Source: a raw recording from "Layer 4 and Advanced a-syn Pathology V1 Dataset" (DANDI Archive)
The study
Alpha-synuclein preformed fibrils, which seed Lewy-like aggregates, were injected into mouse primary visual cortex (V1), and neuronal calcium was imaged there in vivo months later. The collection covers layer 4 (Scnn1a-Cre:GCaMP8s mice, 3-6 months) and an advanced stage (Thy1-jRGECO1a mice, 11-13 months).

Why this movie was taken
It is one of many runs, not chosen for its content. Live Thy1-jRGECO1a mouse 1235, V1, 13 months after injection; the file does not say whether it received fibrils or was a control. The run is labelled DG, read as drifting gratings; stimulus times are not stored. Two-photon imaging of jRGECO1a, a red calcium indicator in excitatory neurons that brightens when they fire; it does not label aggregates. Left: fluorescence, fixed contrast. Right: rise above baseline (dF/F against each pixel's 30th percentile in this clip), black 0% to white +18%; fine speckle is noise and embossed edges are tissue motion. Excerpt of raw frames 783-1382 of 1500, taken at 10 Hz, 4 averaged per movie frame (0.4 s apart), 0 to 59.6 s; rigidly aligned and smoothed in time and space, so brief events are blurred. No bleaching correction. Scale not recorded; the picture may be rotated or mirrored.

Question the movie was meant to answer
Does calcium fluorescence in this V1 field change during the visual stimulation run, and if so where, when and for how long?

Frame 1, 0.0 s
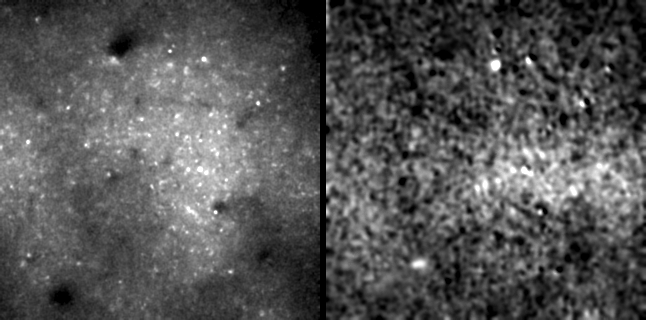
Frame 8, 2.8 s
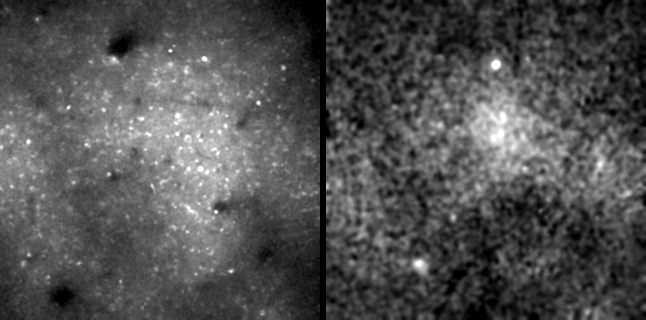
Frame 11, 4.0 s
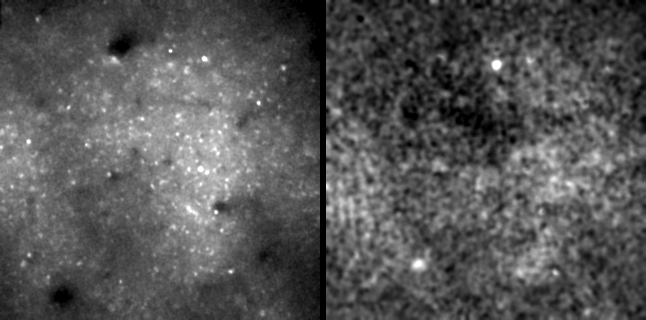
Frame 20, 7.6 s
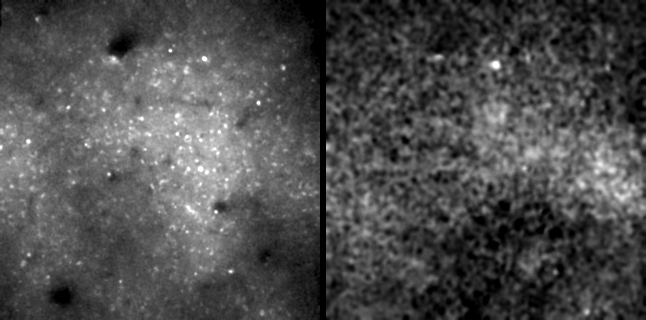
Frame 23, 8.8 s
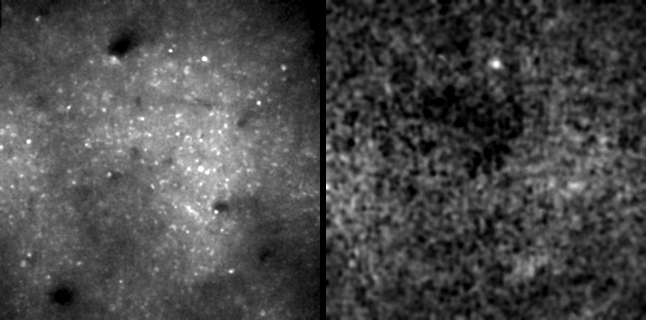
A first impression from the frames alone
One soma or thick process switches between two long-lasting fluorescence states. Seen: the source is high from the first frame to about 8.4 s, fades over about two seconds, stays low for nearly 30 s, then climbs from about 38 to 41 s at the same site and stays high. It looks somewhat smaller in the last frames but is still clearly present at 59.6 s. Neighbouring puncta keep their brightness, and surrounding neuropil rises and falls without it. Known: jRGECO1a follows brief firing with decay within about a second, so states lasting 8 to over 20 s with onsets and offsets of seconds need sustained firing, prolonged raised calcium, or a non-calcium change such as pH or photophysics. Inference: a two-state cell or process, possibly with plateau-like depolarisation, store release or impaired clearance. Treatment is unknown, so pathology cannot be assigned.

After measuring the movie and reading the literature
One cell-sized spot dims, then stays bright again
In the visual cortex of one live mouse, a single cell-sized spot stayed bright for about 9 seconds, was dim for about 30 seconds and then was bright again for about 20 seconds while its neighbours barely changed, probably because calcium in one nerve cell stayed high for unusually long, although the cause was not tested.

The tests that would settle the cause are missing: a calcium-independent channel, a z-stack, stimulus times, an electrical recording and the 10 Hz trace. What follows separates what is seen from what is inferred.

Seen: one cell-sized source exceeds its surroundings by 164 units at 0-8 s, 21 at 20-37 s and 167 at 41.6-58.8 s, while the ring around it changes by about 5%. It rises over about 2.4 s and falls with a time constant near 2.2 s. This high-low-high sequence occurred in 1 of 143 cell-size sources in six movies.

The raw data processing is an unlikely source. The left panel shows the change without saturation or repeated frames. Averaging and smoothing act over about a second, and alignment moves the whole field; neither makes a local 30 s dip. They do soften onsets and hide rapid firing, and the excerpt cuts both bright periods.

Focus change was tested indirectly. The spot dominates the high-minus-low map, 0.40 against 0.08, and nearby structure correlates at 0.994 between states. When the spot returns, surrounding structure does not return to its first pattern (0.970 with the first epoch, 0.988 with the dim one). Against this, two slow components of the remaining field correlate with the spot at 0.38 and 0.48, so focus is unlikely but not excluded.

'Two states' overstates it. The first period sags before falling, its tail is displaced by 2.6 px, and there is only one return. 

Inferred: jRGECO1a half-decay in Thy1 mice is 110-180 ms, so prolonged calcium in one neuron is most likely, about 75%. Sustained firing and altered calcium handling cannot be separated; photophysics or acidity remain possible.

Recurrence is limited. Two strong one-way changes appear in one other mouse (rec_16238664): one gradual fall and one step followed by a ramp. None of the five other movies shows the reversal. Weaker slow sources occur everywhere, including 4 of 128 cell-size sources in spontaneous runs, so I withdraw a contrast between run types. An injected copy of the waveform was found in 20 of 20 trials per movie. Treatment is unknown, so synuclein is not implicated.

The record does not mention it, and no source paper was found. The nearest opened paper reports ultralong calcium signals in cultured GCaMP neurons, possibly linked to cell death; a PFF study found unchanged transient kinetics. What remains new is a single reversible example in vivo with a red indicator.

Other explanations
1. Axial motion of a fixed bright object (about 7%). For: slow drift and the PC3/PC4 correlations. Against: structure does not go high-low-high with the spot; local r 0.994 high versus low; no other site above 0.08. No z-stack, so not closed.
2. pH, photophysics or lysosomal indicator (about 10%). For: lysosomal accumulation is reported in these lines; no second channel. Against: cell-size diffuse source; compact bright puncta nearby stay constant. Untested.
3. Moving fluorescent or non-neuronal cell (about 4%). Against: centre fixed in both epochs. The tail shift of 2.6 px is left unexplained.
4. Grating-driven firing (inside the sustained-firing share). Untested: stimulus times are missing. Neuropil does not follow the spot.
5. Dying or indicator-stressed cell as a cause of prolonged calcium. Untested; one reversal argues against terminal overload. Blur prevents a nuclear-filling claim, although the difference profile peaks at the centre.
6. Processing artefact (about 1%). Left panel alone shows it; 0 saturated source pixels, 0 repeated frames. Averaging 4 frames, 1-2-1 smoothing and alignment of at most 2 px act over about 1 s or shift the whole field, so they cannot make a 30 s local dip. They do blur the onset and hide fast events. The excerpt truncates both high periods. The 30th-percentile baseline and fixed scale make the right panel look more on/off than the linear trace.

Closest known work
Nearest: PMC9699699 (opened, passages). Cultured cortical neurons with GCaMP6m show occasional 'ultralong lasting' calcium signals that may accompany apoptotic death. Same: very long somatic signals under long indicator expression. Differs: GCaMP, virus, culture; here a red indicator in a living mouse, with return after a dim period.
PMC8643497 (opened, passages): PFF-seeded mice, somatosensory cortex; more frequent and larger transients, kinetics unchanged; cites slower decay in a Thy1 alpha-synuclein transgenic. Differs: isolated transients selected; no such plateaus in passages read. The unchanged kinetics speak against assigning this to PFF.
PMC11630621 (opened, passages): seconds-long plateau potentials and persistent firing in rat prefrontal slices under muscarine. Differs: electrical, slice, drug.
PMC6181368 (opened, passages): Thy1-jRGECO1a lines, half-decay 110-180 ms, lysosomal accumulation, no nuclear filling.
Left as new: one in vivo jRGECO1a example with a return. Ten short searches do not establish that none is in print.

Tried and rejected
Claim that spontaneous runs lack long sources: withdrawn. A check listed spontaneous candidates at 9.6 s and 13.2 s, and a check finds 4 of 128 at 8 s or more (amplitude 0.16-0.33); the strongest, rec_16238623 y192 x242, is a ragged slow decline. 
Claim that rec_16238664 y35 x160 stays high 28 s and then falls over 15 s: narrowed; it falls gradually from about 18 to 40 s, half at 33.2 s.
Detector control: the main waveform, injected at 0.45 of local brightness, was found 20 of 20 times in each of six movies; weaker injections were not tried. It tests detection, not cause. The 0.35 cut-off was set after seeing the amplitudes.
The criterion also passes slow drift: 16 of 143... by movie, at least 8 s: main 1/2, rec_16238700 3/3, rec_16238664 7/7, rec_16238663 2/3, rec_16238689 3/80, rec_16238623 1/48, giving 17 of 143; most are weak and not claimed as plateaus.
Main y263 x92 (5 s, at the clip start) fails the 8 s test; y57 x112 beside the vessel is not claimed. Residual correlations with neuropil (-0.21 to -0.45) follow from subtraction. Run type, age, depth and brightness differ together, so no stimulus, age or treatment comparison is made.

